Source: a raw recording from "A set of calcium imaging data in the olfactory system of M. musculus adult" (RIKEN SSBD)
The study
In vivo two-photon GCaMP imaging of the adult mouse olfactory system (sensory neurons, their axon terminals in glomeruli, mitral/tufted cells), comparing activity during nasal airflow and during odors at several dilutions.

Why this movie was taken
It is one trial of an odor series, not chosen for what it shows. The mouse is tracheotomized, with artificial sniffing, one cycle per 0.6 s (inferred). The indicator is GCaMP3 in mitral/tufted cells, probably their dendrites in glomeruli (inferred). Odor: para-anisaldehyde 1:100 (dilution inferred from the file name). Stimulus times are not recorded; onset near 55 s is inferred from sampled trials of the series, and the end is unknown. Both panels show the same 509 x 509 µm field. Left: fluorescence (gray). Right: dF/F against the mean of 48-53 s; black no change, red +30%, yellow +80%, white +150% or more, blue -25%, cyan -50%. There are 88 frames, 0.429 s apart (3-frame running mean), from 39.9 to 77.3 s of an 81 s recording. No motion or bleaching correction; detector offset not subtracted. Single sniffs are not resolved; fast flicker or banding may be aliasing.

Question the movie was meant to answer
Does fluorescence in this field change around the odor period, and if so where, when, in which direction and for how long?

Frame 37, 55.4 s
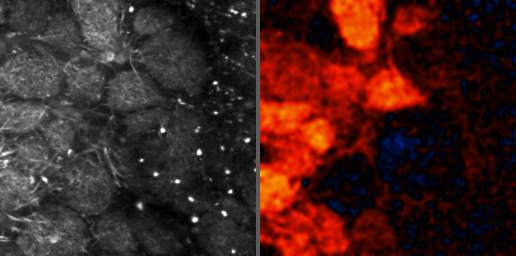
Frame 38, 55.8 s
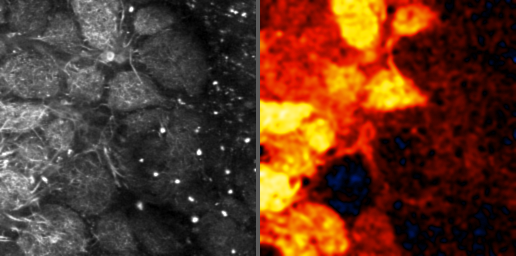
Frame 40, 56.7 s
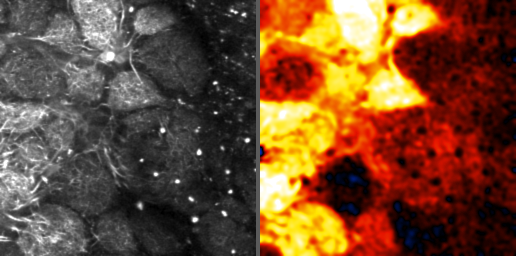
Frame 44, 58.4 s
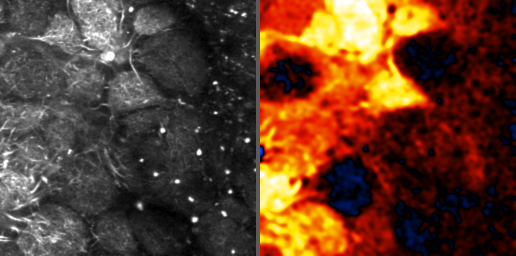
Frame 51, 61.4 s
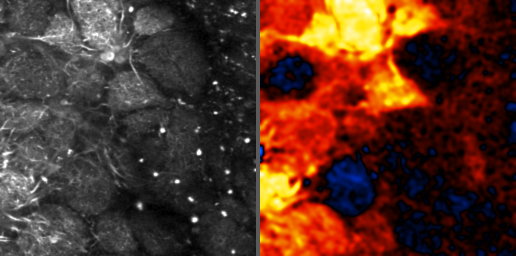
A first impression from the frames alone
One glomerulus has two separate responses to one odor trial: a fast-fading ON response and a long plateau after the collapse. Seen: these tufts jump with the first wave at 55.4 s and fall from about +120% to +50%, mostly by 57.5 s. They hold near +40%, drop to about +10% at 68.3 s, then climb again from 68.7 s to nearly +80% and stay at +60-70% to the end. The second response rises over about 2 s, not in one step, and lasts longer than the first peak. The unit was never suppressed, so simple post-inhibitory rebound fits poorly. Established: GCaMP3 decays much faster than this plateau, and post-odor glomerular ensembles have been reported. Inference: residual odor falling through a concentration window where this receptor drives best while inhibition has weakened, a sensory OFF input, or self-sustained tuft activity. The early fall could then be concentration-dependent block rather than adaptation.

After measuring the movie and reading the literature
One glomerulus responds twice to one odor
In all three trials, one unit of a mouse's smell centre flared at odor onset, faded, dropped when the other responses collapsed, then rose again for at least six seconds, with a ripple at the rate expected from the artificial sniffing.

The cause of this event could not be tested: no odor trace, blank, dilution series or sensory-terminal movie was offered, and the one available test of the concentration idea, that decay should retrace onset, came out against its simplest form.

What is seen is firm. In 1 of 13 measured regions and 3 of 3 trials, a glomerulus at the left edge gives two large excitatory phases to one odor. In the main trial its tufts peak near +173% at 56.2 s, fall below half within 1.7 s, and hold near +56%. They drop with the field to +11% at 68.2 s, then climb to a mean of +89%. The late phase is 0.44-0.51 of the first peak and 1.4-1.6 times the odor plateau. Its end is not recorded.

Processing does not explain it. Shifts are below one pixel and saturation is negligible. The 3-frame mean blurs timing by about a frame but cannot create a phase of some 20 frames. Both phases light the same strands (partial correlation 0.56-0.58; shifted controls at most 0.28), while tissue just below responds only at onset.

The late phase carries a ripple at 0.64-0.66 Hz, where a 0.6 s sniff sampled every 0.429 s should alias. Noise passed through the same averaging does not reproduce it (p about 0.0002 per trial). The sniff period is inferred, but sniff locking is likely and argues against activity independent of breathing. It does not prove that odor remains: another glomerulus, G, ripples before odor and more strongly afterwards, with little or no odor-onset response.

Two causes stay close. Residual odor at falling concentration, acting on a sensitive glomerulus held down at full strength, is my choice at about 42%. Rise-then-fall concentration responses are common in such glomeruli (PMC11908152). Release or rebound riding on airflow is about 38%: the neighbour above dips below baseline at offset and recovers in parallel (r 0.78-0.97), and its ripple also grows. The first reader dismissed rebound because the unit was never suppressed; inhibition can hide under excitation. Conduction block is conjecture.

The nearest paper I opened, PMC13066794, already shows long post-odor glomerular activity, with nearly exclusive ON and OFF ensembles. What is left is modest: one glomerulus that does both, with a dip between and a sniff-rate ripple. The source paper could not be read. An odor detector trace with blank and dilution trials would decide.

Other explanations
1. Post-odor release or rebound acting on airflow input, in bulb or sensory neurons (about 38%, raised after the added tests).
For: the large neighbour dips to -14 to -19% at offset and then rises in parallel with T (r 0.85, 0.97, 0.78 in trials 8, 7, 9); its ripple goes from 0.010-0.014 before odor to 0.028-0.036 late, and G's also grows, as expected if airflow drive is enhanced after odor; long OFF ensembles occur with PID-checked odor timing (PMC13066794). Inhibition of T could be hidden under excitation.
Against: T's own pre-odor ripple is small (0.008-0.014), so its gain would have to grow about 4- to 9-fold. Both trends also fit residual odor.

2. Self-sustained tuft activity (about 8%).
For: flat for 5 s or more, longer than GCaMP3 decay (established knowledge).
Against: sniff-rate ripple in 3 of 3 trials. Sniff-gated intrinsic activity is not excluded.

3. Sensory OFF receptor, or a second odor component clearing more slowly (about 9%). Not testable here.

4. Drift, processing, or two overlapping glomeruli (about 3%).
Against: sub-pixel shift, 3 of 3 repeats, shared strands beyond shifted controls. Overlapping dendrites remain a small possibility.

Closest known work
NEAREST, opened: PMC13066794. Two-photon imaging of mitral/tufted glomeruli in awake mice, 5 s odors, PID-checked timing; OFF responses lasting many seconds. Same: glomerular activity long after odor. Left as new: one glomerulus with both phases and a dip between, and a sniff-rate ripple in the second. That paper stresses nearly exclusive, anticorrelated ON and OFF ensembles; I did not see its individual glomerular traces, which may include such units.

PMC11908152 (opened): rise-then-fall concentration responses in nearly half of mitral/tufted glomeruli, explained by inhibition. Differs: concentration series; no second phase after offset in the passages read.

PMC3578271 (opened): OFF responses in juxtaglomerular cells that follow stimulus end. Differs: separate ON and OFF cells, transient.

PMC6397952 (opened): mitral/tufted cells selective for concentration increments or decrements. Differs: spikes per sniff, steps.

PMC8474650 (opened, a check, searched words absent): bulb contributes to adaptation, by abstract only.

PMC4585128 (not opened, abstract): habituation after 30 s odor reflects peripheral input.

Recalled only: Patterson et al. 2013 (odor afterimage), Lecoq et al. 2009 (peripheral adaptation).

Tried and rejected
- Onset-retrace test: late patterns match onset weakly (r 0.15-0.42 after 74 s). Slow indicator and unequal adaptation limit the test.
- Late blocks peaking early or adapting more: inconsistent across trials.
- Ripple as proof of residual odor: rejected; G ripples before odor.
- 'Ripple vanishes wherever activity vanishes': too broad. Of 8 regions with an ON response and almost none late, it fell in 7 in all three trials; the bottom-left one kept it in two (22 of 24 region-trials fell).
- Sniff-phase lag of the late phase (about 0.6 rad later in each trial): not claimed; a 0.01 Hz error in sniff frequency gives as much.
- Drift, saturation, repeated frames: rejected. Running-mean noise as the ripple's source: rejected.
- Full inversion of the color panel: not done; its mean colors follow the same order.

